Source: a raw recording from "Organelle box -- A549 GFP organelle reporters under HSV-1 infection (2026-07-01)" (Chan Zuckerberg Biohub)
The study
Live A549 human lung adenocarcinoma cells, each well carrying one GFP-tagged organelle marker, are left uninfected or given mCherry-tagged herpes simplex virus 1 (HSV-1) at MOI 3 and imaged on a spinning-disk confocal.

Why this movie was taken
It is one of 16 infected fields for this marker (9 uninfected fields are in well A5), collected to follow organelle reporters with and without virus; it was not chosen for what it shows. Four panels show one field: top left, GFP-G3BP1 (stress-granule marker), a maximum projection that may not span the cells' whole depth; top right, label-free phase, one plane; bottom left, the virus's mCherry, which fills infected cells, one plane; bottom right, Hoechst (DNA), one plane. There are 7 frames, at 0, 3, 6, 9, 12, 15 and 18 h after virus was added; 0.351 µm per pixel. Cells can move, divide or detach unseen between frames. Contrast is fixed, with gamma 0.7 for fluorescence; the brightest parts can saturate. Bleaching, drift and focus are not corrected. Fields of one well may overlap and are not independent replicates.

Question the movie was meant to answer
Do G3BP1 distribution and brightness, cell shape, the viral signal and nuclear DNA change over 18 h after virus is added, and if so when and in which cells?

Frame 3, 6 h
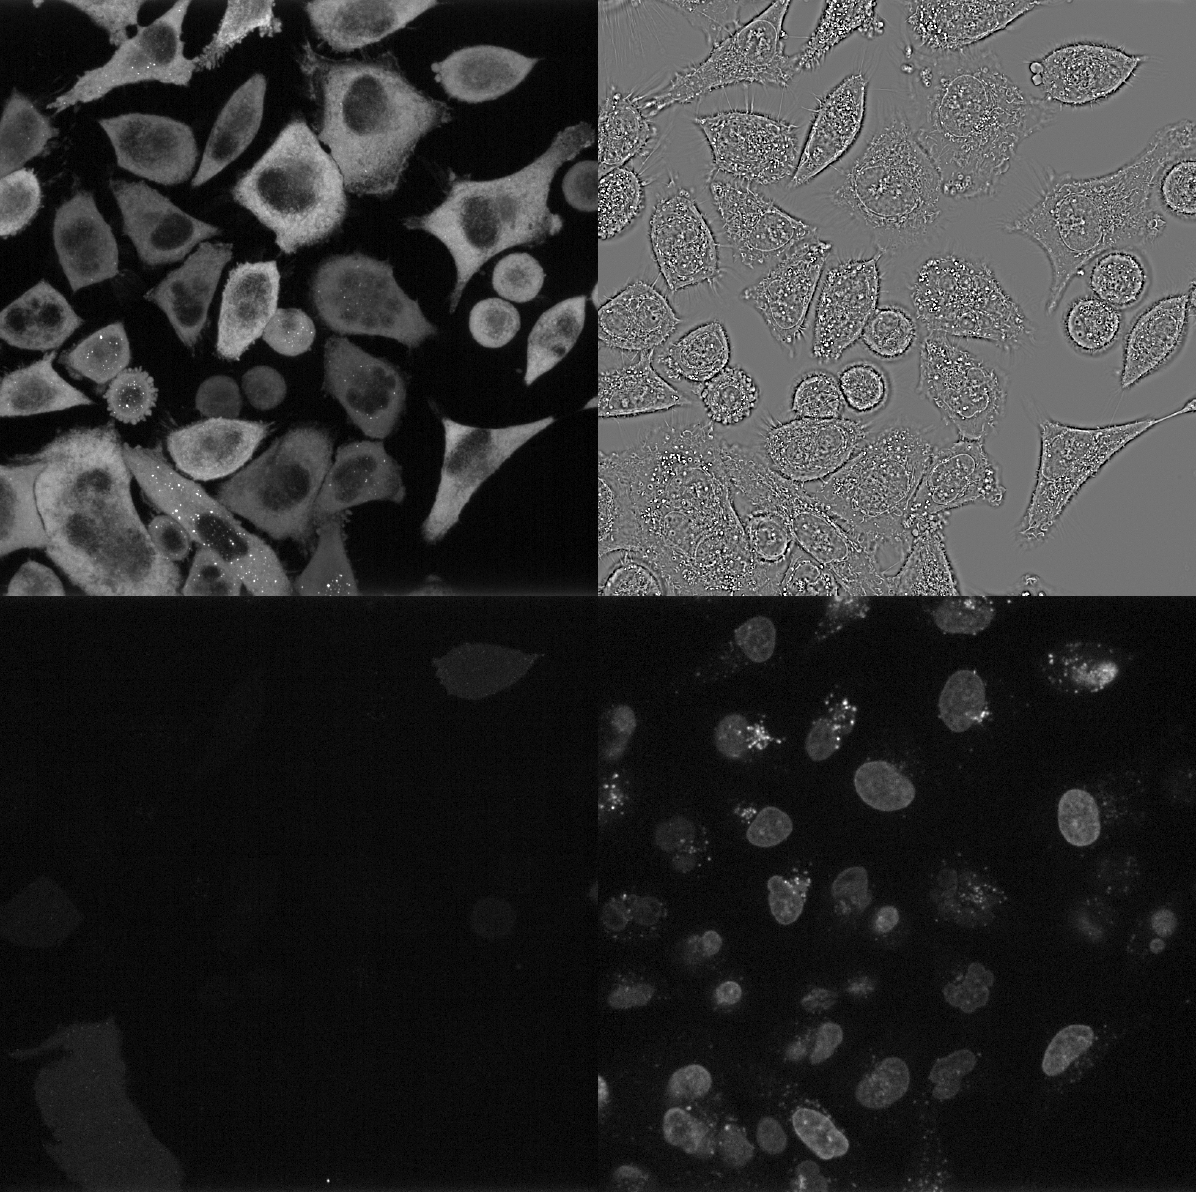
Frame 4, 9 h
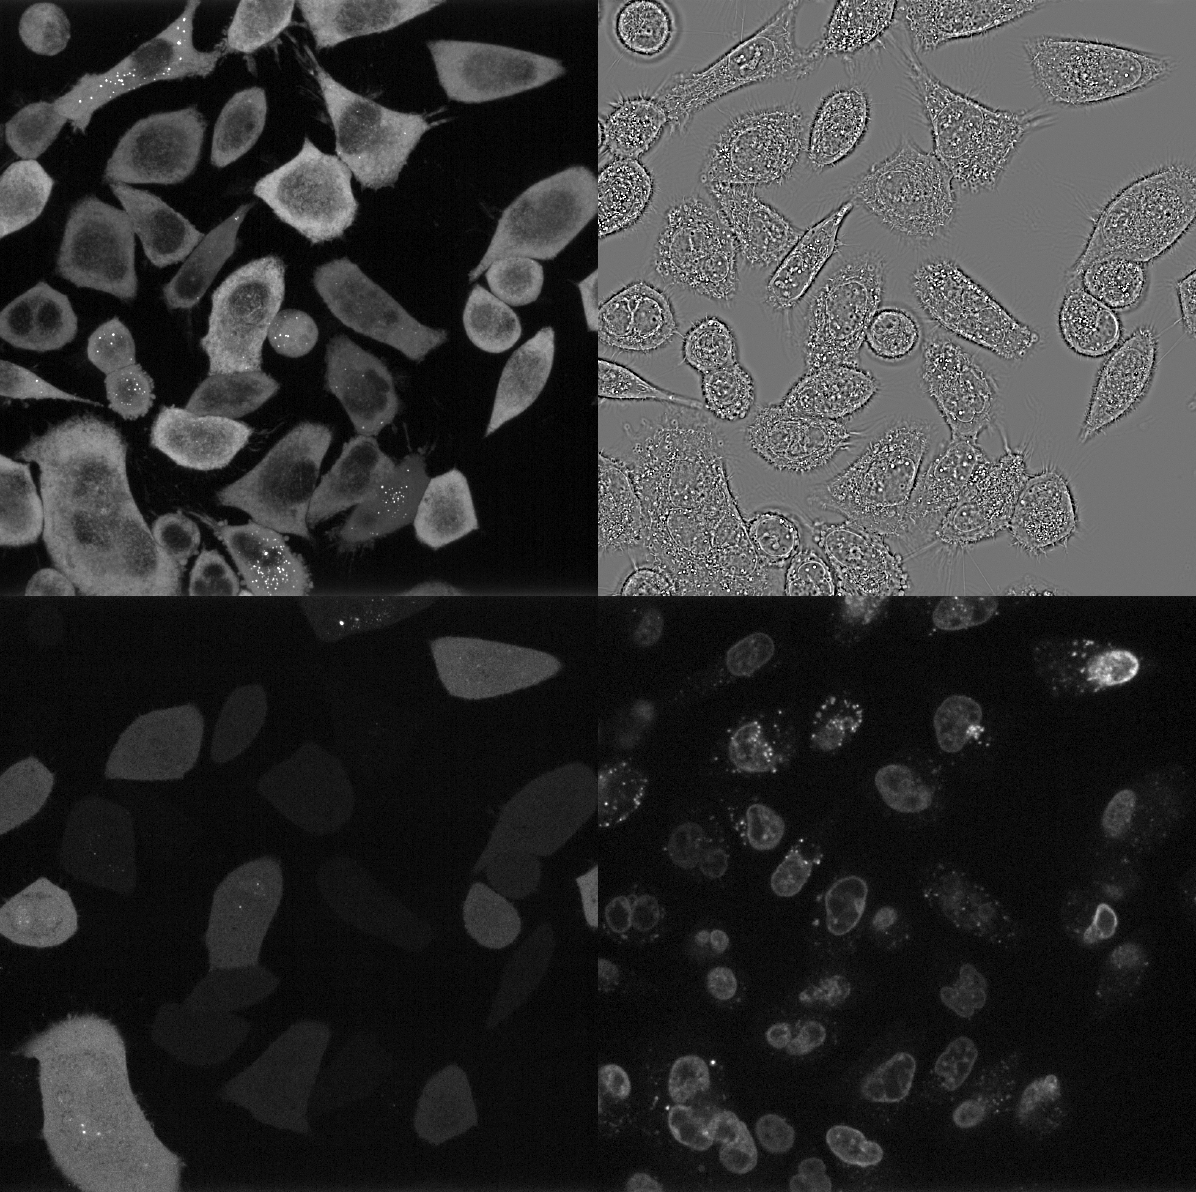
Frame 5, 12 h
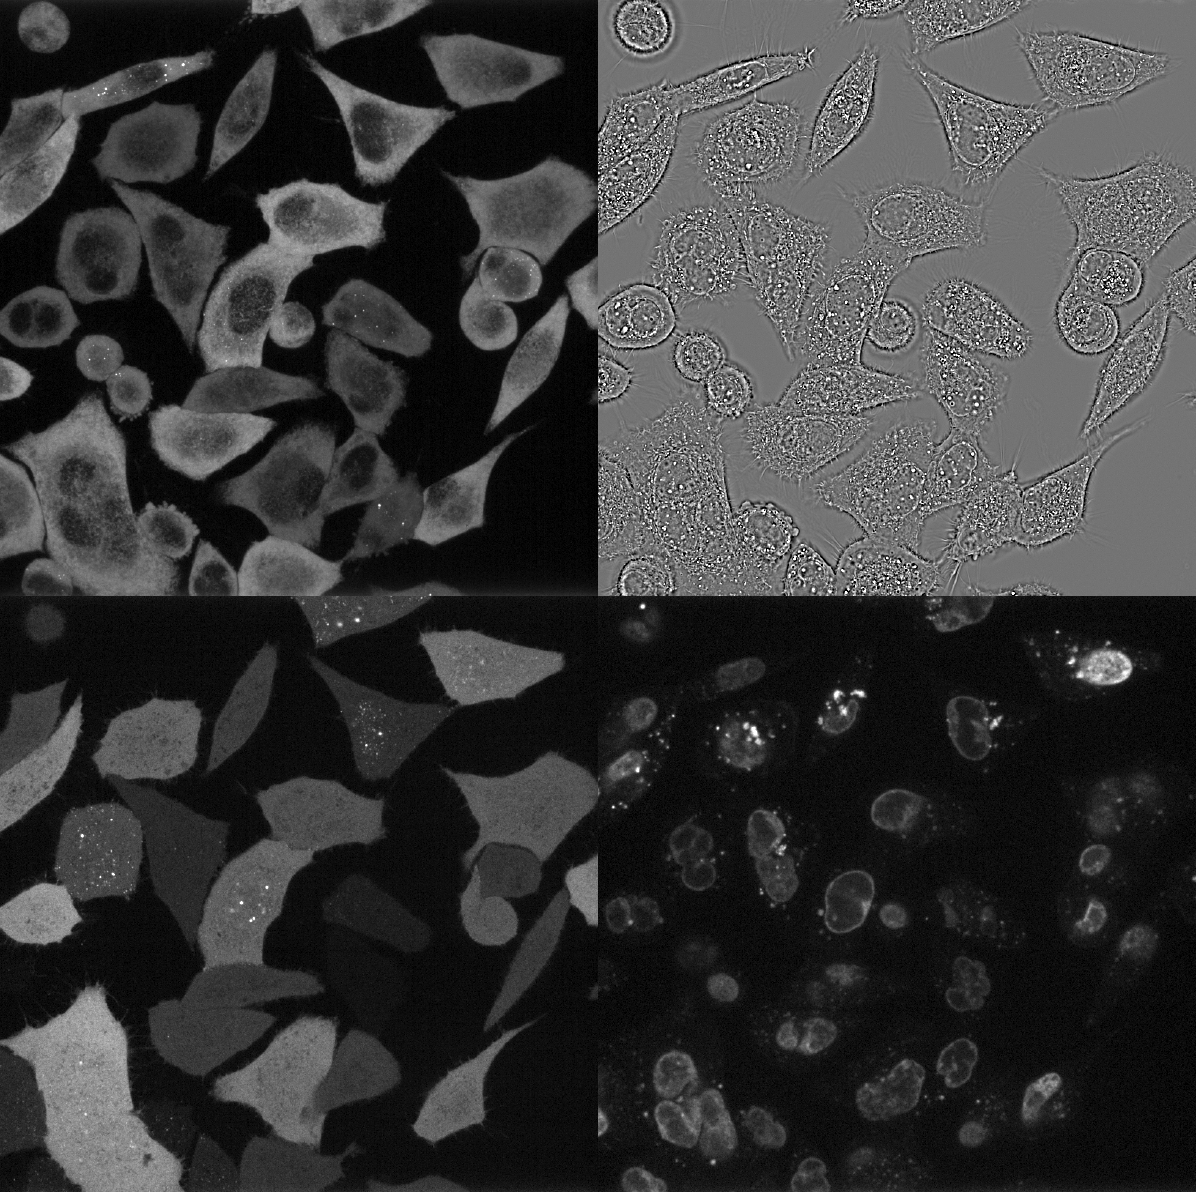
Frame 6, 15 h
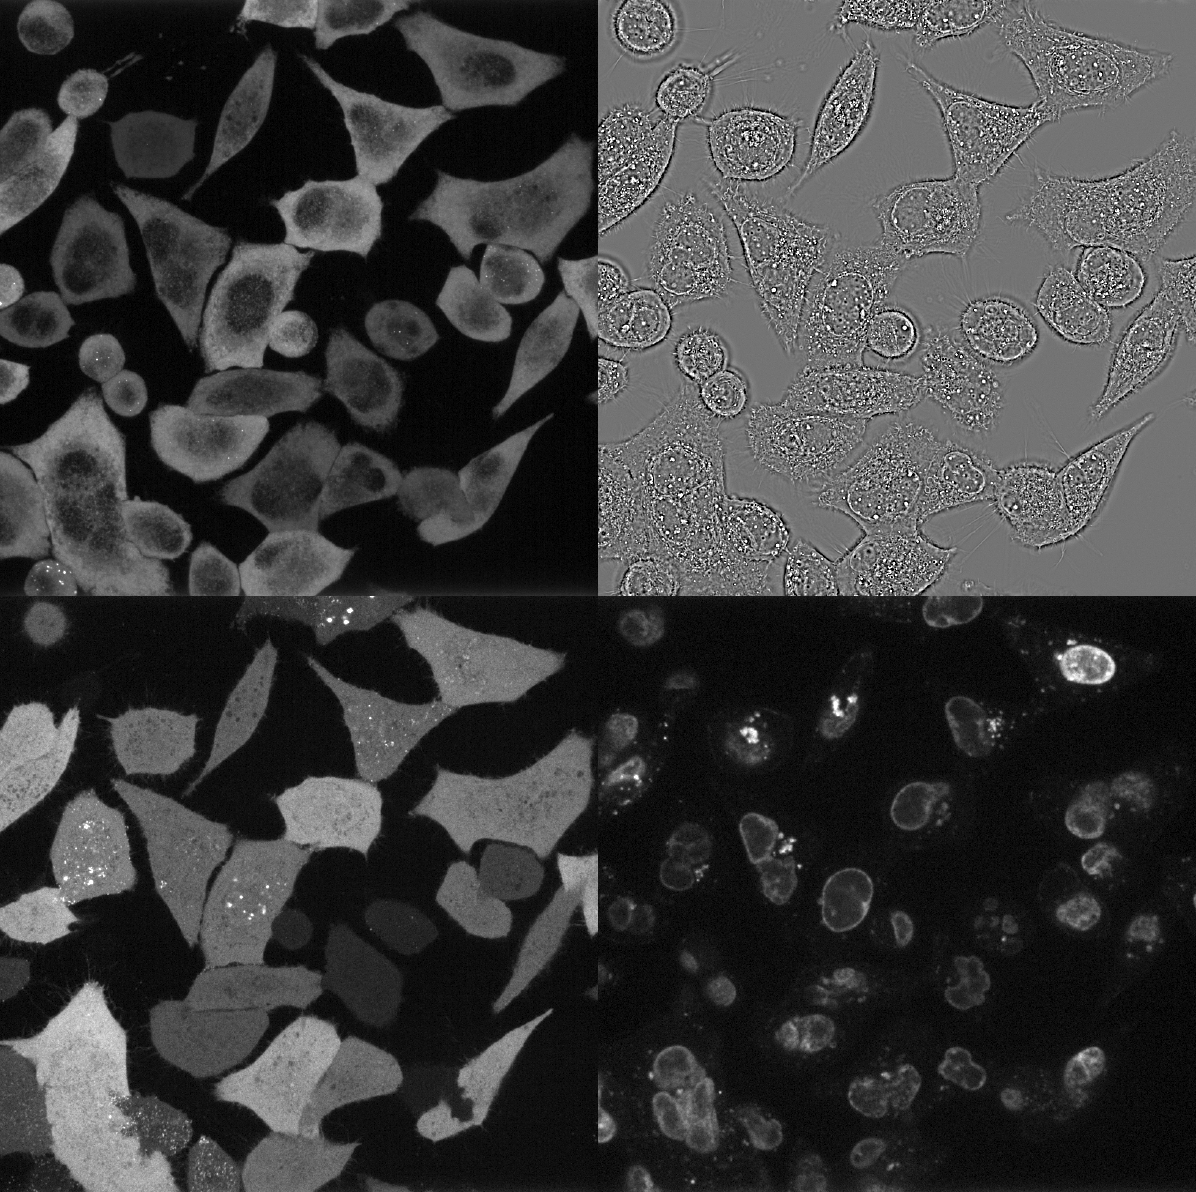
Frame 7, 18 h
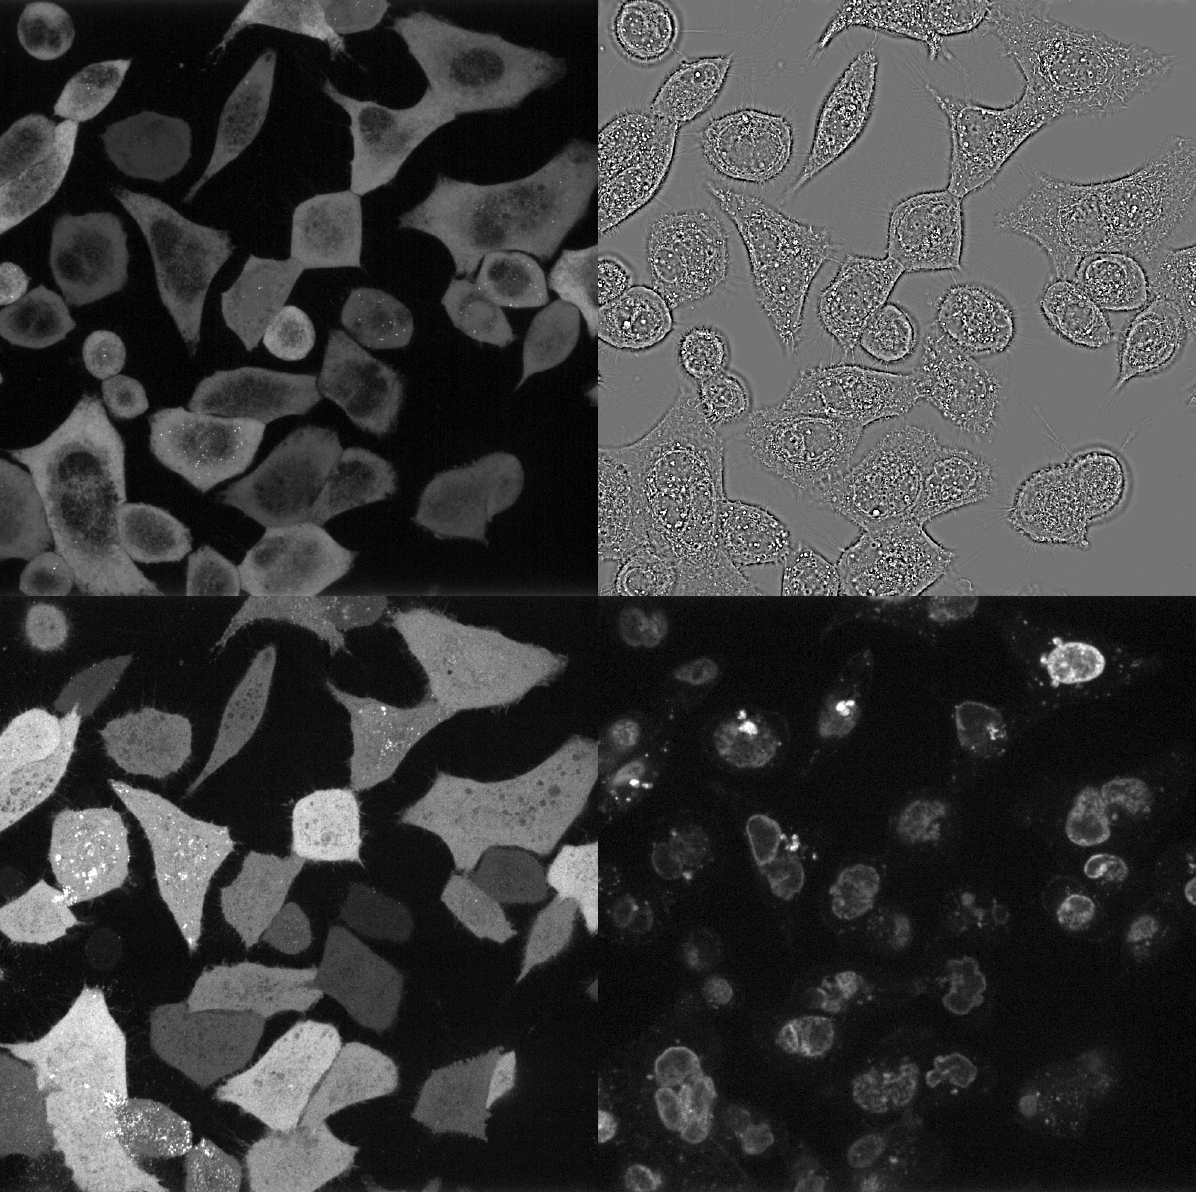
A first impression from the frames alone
Very bright mCherry puncta appear in cells whose cytoplasm is still dim. Seen: at 9 h the cell at the upper border has only faint diffuse mCherry but already contains a few very bright puncta. At 12 h it and the dim concave cell below it hold bright clusters, while several brighter cells have none. If puncta simply collected the cell's own reporter, they should be clearest in the longest and strongest expressers. Inference: these cells may have taken up mCherry-containing debris or vesicles from infected neighbours, may deliver reporter to lysosomes unusually fast, or may have autofluorescent lysosomes. Established: mCherry resists acid and proteolysis, so it can persist in lysosomes.

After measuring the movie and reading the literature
Early bright viral spots lie mostly inside nuclei
Bright red spots in dim herpes-infected cells are real, but the brightest early ones overlie the nucleus, which fits viral protein made by the cell itself better than debris or lysosomes; what the spots are made of was not tested.

What cannot be settled here comes first: the record names no mCherry fusion, no lysosome or capsid marker was imaged, and mCherry and Hoechst are single planes.

The observation is real. At 9 h the upper-border cell has diffuse mCherry just above background (29 grey against 11), yet its brightest punctum is saturated, at least 22 times its surroundings. The concave cell below has none at 9 h and, still dim at 12 h, holds two saturated foci among many weaker ones.

The interpretation is not supported, because of where the bright early spots lie. Over four infected fields the brightest spots fall in nuclear masks in 16 of 16 cases at 9 h and 49 of 55 at 12 h; the nuclear share of the local mCherry region predicts 8.9 and 25.2. Displacing the masks 30 pixels lowers the fractions to 0.42 and 0.36. In the concave cell 10 of 11 spots at 12 h are nuclear; in the top cell 4 of 4 at 9 h but only 5 of 11 at 12 h. Overlays agree. Lysosomes and engulfed debris would be cytoplasmic, so they are unlikely for these foci.

Several measurements limit this. At 12 h 80 of 240 spots lie outside masks, and six bright ones in one edge cell do too. At 9 h one field has only 8 of 15 in nuclei. The single bright 6 h spot coincides with Hoechst and GFP granules and is probably an autofluorescent or lysosomal granule, although two uninfected fields show none in 14 frames. Uptake, lysosomes or autofluorescence may therefore account for some spots outside the nucleus.

Dim cells are not favoured: spot-positive nuclei at 12 h are 4/36, 10/40 and 9/33 from dimmest to brightest third.

With time the bright spots become less nuclear (57 of 87 at 18 h), while nuclei with a perinuclear ring spot rise from 0/68 to 47/130. As a trend, nucleus first and cytoplasm later is the order of herpesvirus capsid assembly and exit, though 16 of 88 weaker spots at 9 h already lie outside. The nearest paper opened, PMC3432071, reports nuclear aggregates with VP26 capsid tags in 25% of nuclei at 6 h and 70% at 10 h. I therefore infer nuclear clusters or aggregates of the cell's own viral product, probably capsid-tagged (about 55%). Against that tag, most nuclei lack bright foci and mCherry is nearly even between nucleus and cytoplasm.

The GFP projection and display scaling cannot create this mCherry-Hoechst overlap. All infected fields share one well. What remains new is only the setting, live A549 cells, so the interest is low.

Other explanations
1) Free or other mCherry product clumping in nuclear viral compartments, no capsid tag: about 30%. Explains the even fill; does not readily explain small bright dots at cell edges later.
2) Uptake of neighbours' debris: about 5% for the brightest 9-12 h spots, against because they overlie nuclei (49/55 at 12 h). Open for the third of 12 h spots outside masks and for late cytoplasmic and edge clusters; never tested directly.
3) Own reporter delivered to lysosomes: about 5% for the brightest early spots, same objection; open for cytoplasmic spots, including the concave cell's juxtanuclear group at 18 h.
4) Autofluorescent granules: about 3% for the named spots. Against: none at threshold in two uninfected fields, none in the named cells before 9 h. For: one 6 h spot matching Hoechst and GFP granules, so this does occur in the infected well.
5) Spots above or below the nucleus: about 5%; each of mCherry and Hoechst is one plane, not guaranteed the same.
The capsid-tag reading (best explanation), 1 and the remaining doubt compete as identities; 2-5 compete as locations or sources.

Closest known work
PMC3432071 (PLoS One 2012; passages opened), nearest: fluorescent VP26 HSV-1 makes nuclear aggregates in a fraction of cells that rises with time (25% at 6 h, 70% at 10 h with GFP-VP26, Vero, MOI 10), plus cytoplasmic capsid dots; mRFP-VP26 makes fewer and later; aggregates often lack capsids. Same: nuclear foci, cell-to-cell differences, cytoplasmic dots. Differs: fixed Vero and RPE cells, known tag; here live A549, MOI 3, unnamed mCherry product. Left as new: only the cell type and live timing, 10/68 to 39/130 nuclei, with an unknown construct.
PMC4664988 (review, passages opened): VP26 is the commonest capsid tag; nuclear 'assemblons' regarded as dead-end aggregates.
PMC12716837 (passages opened): eYFP-VP26 puncta in nuclei and cytoplasm match capsids.
PMC2913958 (passages opened): GFP-UL35 virus gives nuclear puncta.
PMC3116869 (abstract only): PRV VP26-mRFP accumulates in nuclei.

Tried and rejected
First spot-count run returned no output; rewritten. Tests run: uninfected fields, Hoechst-granule overlap (22), GFP at spots (18), size and saturation (18), dim-cell preference (26), local nuclear-area expectation, mask displacement and named-cell counts (36). Masks clip some nuclei and include some Hoechst granules; the 6 h spot counted as nuclear in a check is a false nuclear call, shown in a check. Gamma is undone only approximately and saturated contrasts are lower bounds. Maximum projection concerns GFP only, so it cannot produce mCherry-Hoechst overlap; no averaging is stated, and size reduction can merge neighbouring spots but cannot make saturated multi-pixel foci (up to 33 px) over nuclei. Searches for an A549 or archive paper found none.

